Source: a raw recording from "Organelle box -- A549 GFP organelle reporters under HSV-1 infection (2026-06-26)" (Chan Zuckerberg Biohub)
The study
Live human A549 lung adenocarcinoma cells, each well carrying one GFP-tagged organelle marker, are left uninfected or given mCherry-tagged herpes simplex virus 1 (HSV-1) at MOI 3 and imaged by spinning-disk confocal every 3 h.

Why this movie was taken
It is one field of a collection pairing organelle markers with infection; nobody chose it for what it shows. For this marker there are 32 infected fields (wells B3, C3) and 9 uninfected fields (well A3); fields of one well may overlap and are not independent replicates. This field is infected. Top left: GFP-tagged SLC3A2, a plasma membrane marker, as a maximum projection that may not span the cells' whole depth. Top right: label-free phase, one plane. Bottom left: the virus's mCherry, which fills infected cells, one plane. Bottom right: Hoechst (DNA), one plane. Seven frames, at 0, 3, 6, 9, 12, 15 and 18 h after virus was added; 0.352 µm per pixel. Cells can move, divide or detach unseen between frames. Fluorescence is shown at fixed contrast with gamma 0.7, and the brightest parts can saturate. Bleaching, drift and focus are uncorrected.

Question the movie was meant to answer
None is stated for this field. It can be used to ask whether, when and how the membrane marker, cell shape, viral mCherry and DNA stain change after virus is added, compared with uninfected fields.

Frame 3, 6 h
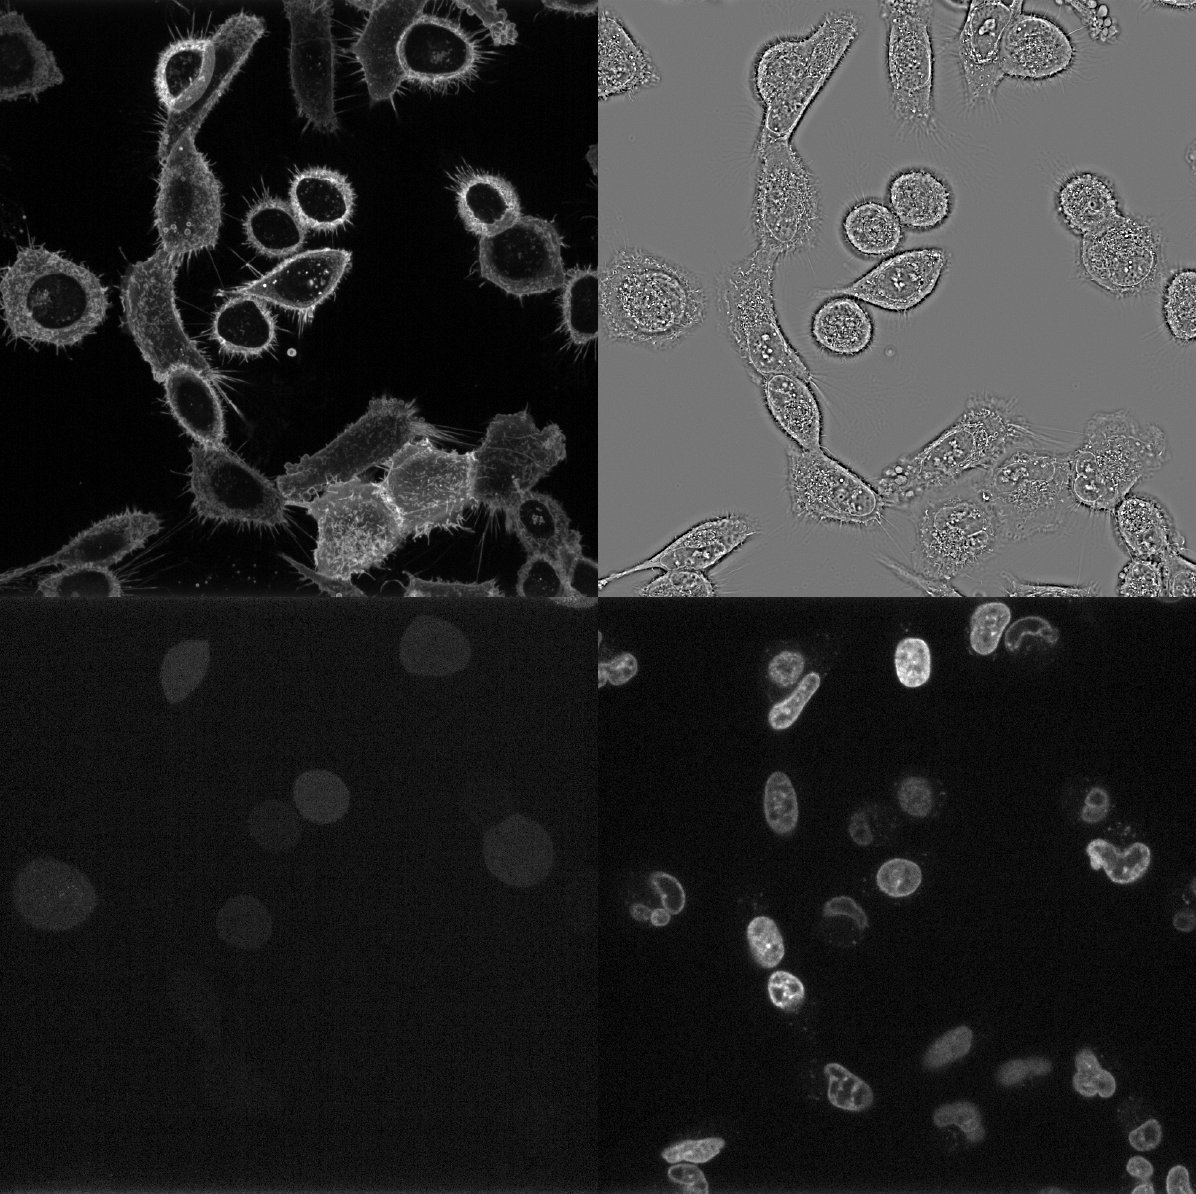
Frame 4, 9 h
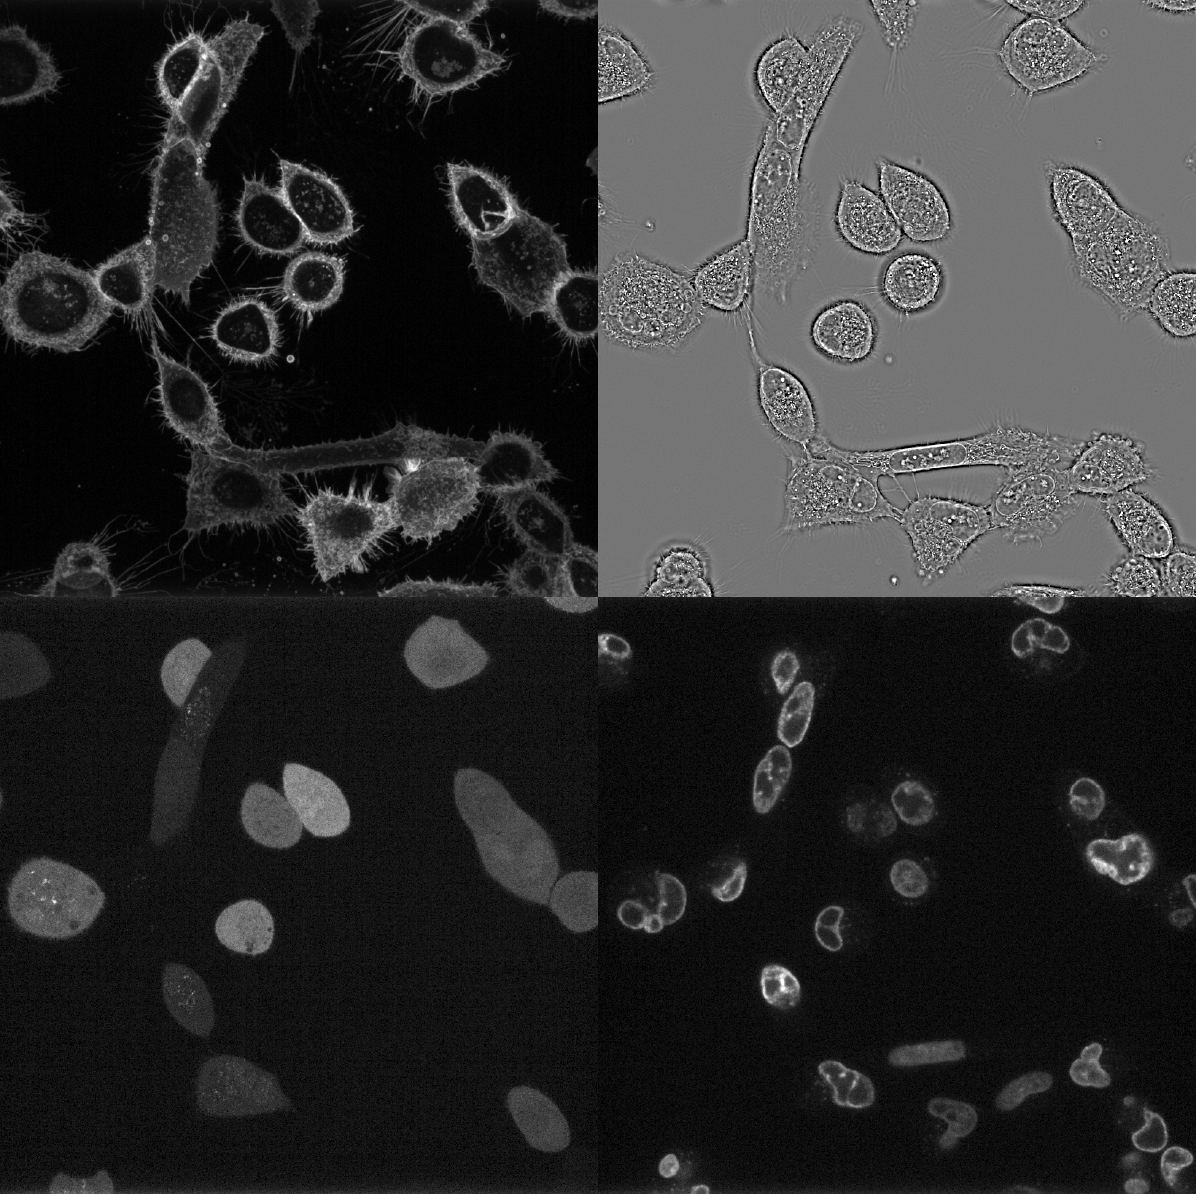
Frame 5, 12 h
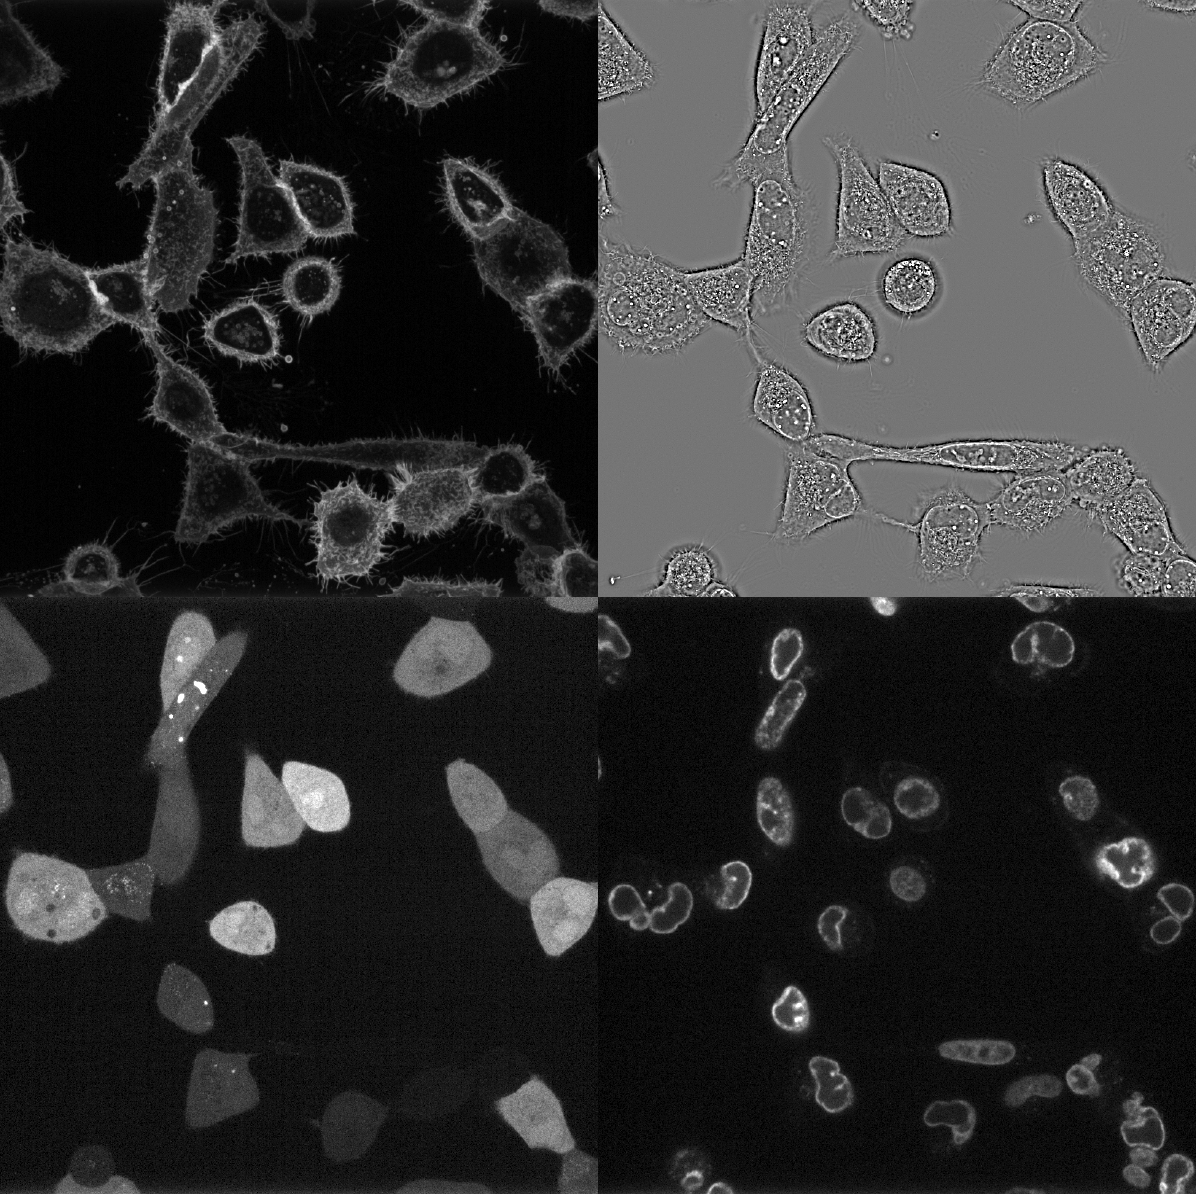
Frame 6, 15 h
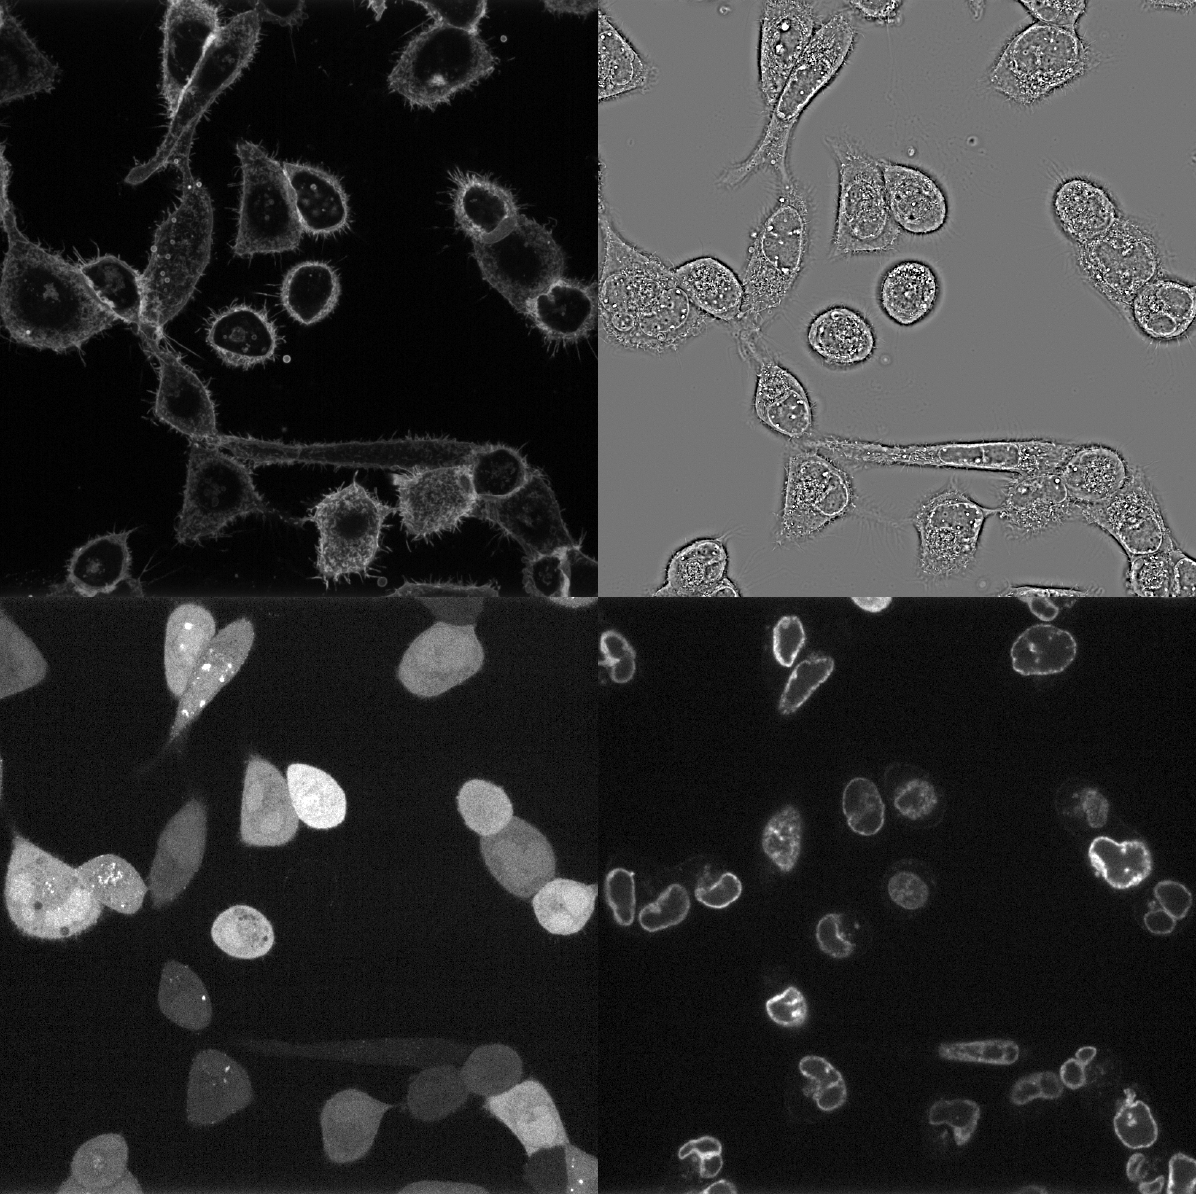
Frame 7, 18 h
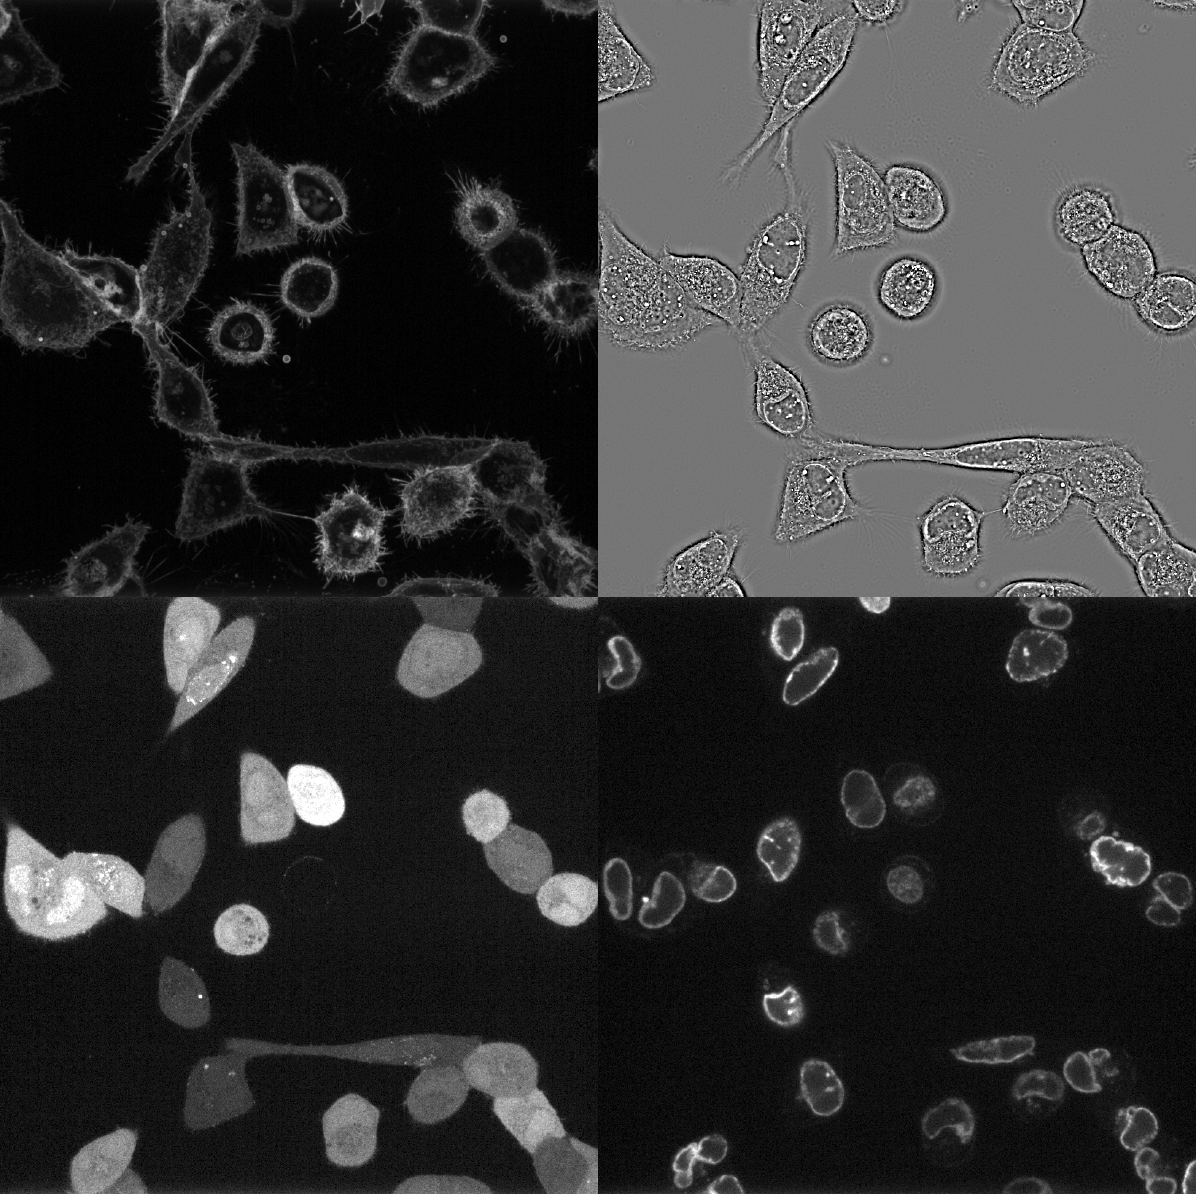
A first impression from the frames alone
A cell with no internal mCherry acquires a thin mCherry line along its edge only late, when its neighbours are strongly infected. Seen: this cell rounds between 6 and 9 h, keeps granular, even Hoechst and has no internal mCherry through 18 h. A broken mCherry line appears at its edge at 15 h and is clearer at 18 h. Its SLC3A2 edge was brighter at 12 h without any mCherry, which argues against bleed-through. Inference: viral particles or debris carrying the tagged product may collect on a cell that does not express the virus. If so, the cell acts as a detector of material released by neighbours that still look intact. Alternatives are thin cortical autofluorescence in a dying cell, or a neighbour's processes wrapped around it.

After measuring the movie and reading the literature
Virus-coloured rim appears late on an uninfected-looking cell
One rounded cell that never lights up inside with the virus's red protein gains a thin broken red line on its outer edge 15–18 hours after virus was added; material shed by infected neighbours is the likeliest source, but what the line is made of was not tested.

Untested first: nothing here identifies the material, and no z-stack, surface stain or viability dye exists. What follows is one cell with a rim, plus weaker related cases.

The observation holds. The central round cell, a teardrop at 6 h, keeps granular Hoechst and no internal viral mCherry to 18 h. Its edge is flat at 9 and 12 h, then peaks at 39 over 30 at 15 h and 47 over 30 at 18 h. Against outlines displaced to empty places, the rim is 5.6 versus 0.1 +/- 1.2 at 15 h (null maximum 6.4) and 13.5 versus 0.04 +/- 0.73 at 18 h. mCherry is a single plane and the line is visible in raw frames, so neither projection nor averaging made it.

Bleed-through fails: SLC3A2 falls as mCherry rises. Scatter is unlikely: a neighbour was as bright at 12 h without a rim. A Hoechst edge predates the mCherry. The single uninfected outlier shows no rim when inspected.

How general is it? A continuous rim occurs on this cell alone among four infected fields. Puncta near mCherry-negative nuclei occur at 13 of 51 infected and 2 of 250 uninfected cell-times, but some are internal and some belong to neighbours. At 18 h only two negative cells remain and both have peripheral mCherry; the C_3_1 one has puncta while a neighbour's mCherry-positive thread touches it. In C_3_8 a cell has peripheral puncta at 15-18 h, but its interior is rising then and its earlier puncta were not peripheral, so it does not show arrival before expression. Another C_3_8 cell, dim and closely flanked by bright cells, has no rim.

Shed or transferred material stuck to the cell surface remains the best explanation, at about 60%. A neighbour's thin sheet is next, though bright cells lie 8-10 µm away and no bridge is seen. The cell's own abortive product or dying-cell fluorescence are possible. The first reader's "detector of released material" goes beyond one cell: the bright arc's bias toward neighbours is weak (-0.47 at 18 h, 0.11 at 15 h).

This would be ordinary herpesvirus biology. The nearest work filmed HSV-1 particles passing to an uninfected cell at about 14 h, with expression about 4 h later; virions also bind and stay on cell surfaces. Left as new is only the rim-like distribution. The more interesting reading, a refractory cell gathering virus without being infected, resembles accumulation under superinfection exclusion or abortive infection, but rests on one rim followed for 3 h. The rest of the 32 fields, a z-stack and surface anti-glycoprotein staining would decide.

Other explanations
1. A neighbour's thin sheet or process round the cell (about 15%). For: a touching thread in C_3_1; mCherry is one plane. Against: no bridge seen in the main movie, nearest bright cells 8-10 µm away on the closest sides, and the 15 h signal is spread round several sides. Not excluded without a z-stack.
2. The cell's own early or abortive product at or under the membrane (about 10%). For: internal puncta occur in other still-negative cells. Against: interior at background in this cell.
3. Cortical autofluorescence or dye in a dying cell (about 8%). For: faint Hoechst edge, sector correlation 0.47 with mCherry at 18 h. Against: that edge is present at 12 h before mCherry; outline and filopodia persist. No viability dye.
4. Light from bright neighbours scattered or refracted at the round edge (about 5%). For: correlation with closeness at 18 h (-0.47). Against: the lower neighbour was as bright at 12 h (546; then 589, 560) without a rim. The pair rose from 482 to at least 546 and saturates in part, so its growth is a lower bound.
5. GFP bleed-through (under 2%). For: sector correlation 0.55 at 18 h. Against: SLC3A2 falls as mCherry rises; uninfected rims up to 937 units show none.

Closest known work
Nearest: PMC10883806 (opened, passages). HSV-1 in Vero cells: a cluster of fluorescent particles is transferred from an infected to an uninfected cell at about 14 h, and the recipient expresses virus about 4 h later. Same: late arrival of virus-coloured material on a cell without expression. Differs: labelled particles and fast imaging; a projection-delivered bolus. Left as new here: only a rim-like distribution on one A549 cell, of unproven identity.
PMC8704881 (opened, passages): review; virions bind heparan sulfate, and most progeny stay on the infected cell's surface. Differs: producer cells.
PMC4256261 (opened, passages): PRV particles stay attached to the outer surface after exocytosis. Differs: producer cell, other virus.
PMC9241892 (opened, passages): PRV virions accumulate at the plasma membrane under superinfection exclusion. Differs: added virus on already infected cells.
PMC6570482 (opened, passages): abortively infected, reporter-negative cells after HSV-1. Differs: no surface particles in the passages read.
PMC5742154 (abstract only): HSV-1 light particles, candidate material.

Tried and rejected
- Automated edge measurement: gave 17.5 for this cell at 9 h and 21.9 for another main-movie cell. The first conflicts with the hand-centred flat profile and I attribute it to bright neighbours; the second cell, inspected, has an inner cluster of puncta and a bright neighbour but no rim (a check image). The 7.7 at 12 h for the elongated cell shows no rim when inspected. The method is used only for uninfected fields.
- Uninfected outlier (10.6, A_3_7 at 15 h): inspected, no rim visible (a check image); it sits near the bottom of the field, where the camera background brightens.
- My first statement that the arc faces a pair about 4 µm away is withdrawn: 9-11 µm to the bright-cell mask, and direction bias is weak.
- My first reading of C_3_8 as delivery then expression is withdrawn as a claim.
- Hoechst edge as viral DNA: present at 12 h, so not pursued.
- Literature searches on non-permissive cells and on filopodial transfer gave no closer match.
- Projection or processing: mCherry is a single plane, so a projection cannot make the rim; only SLC3A2 is a projection, so the two channels' relative position is approximate. Radial averaging did not create it, as it is visible in single unaveraged frames. Gamma was inverted; 8-bit rescaling limits small intensities. 3 h sampling hides its onset.

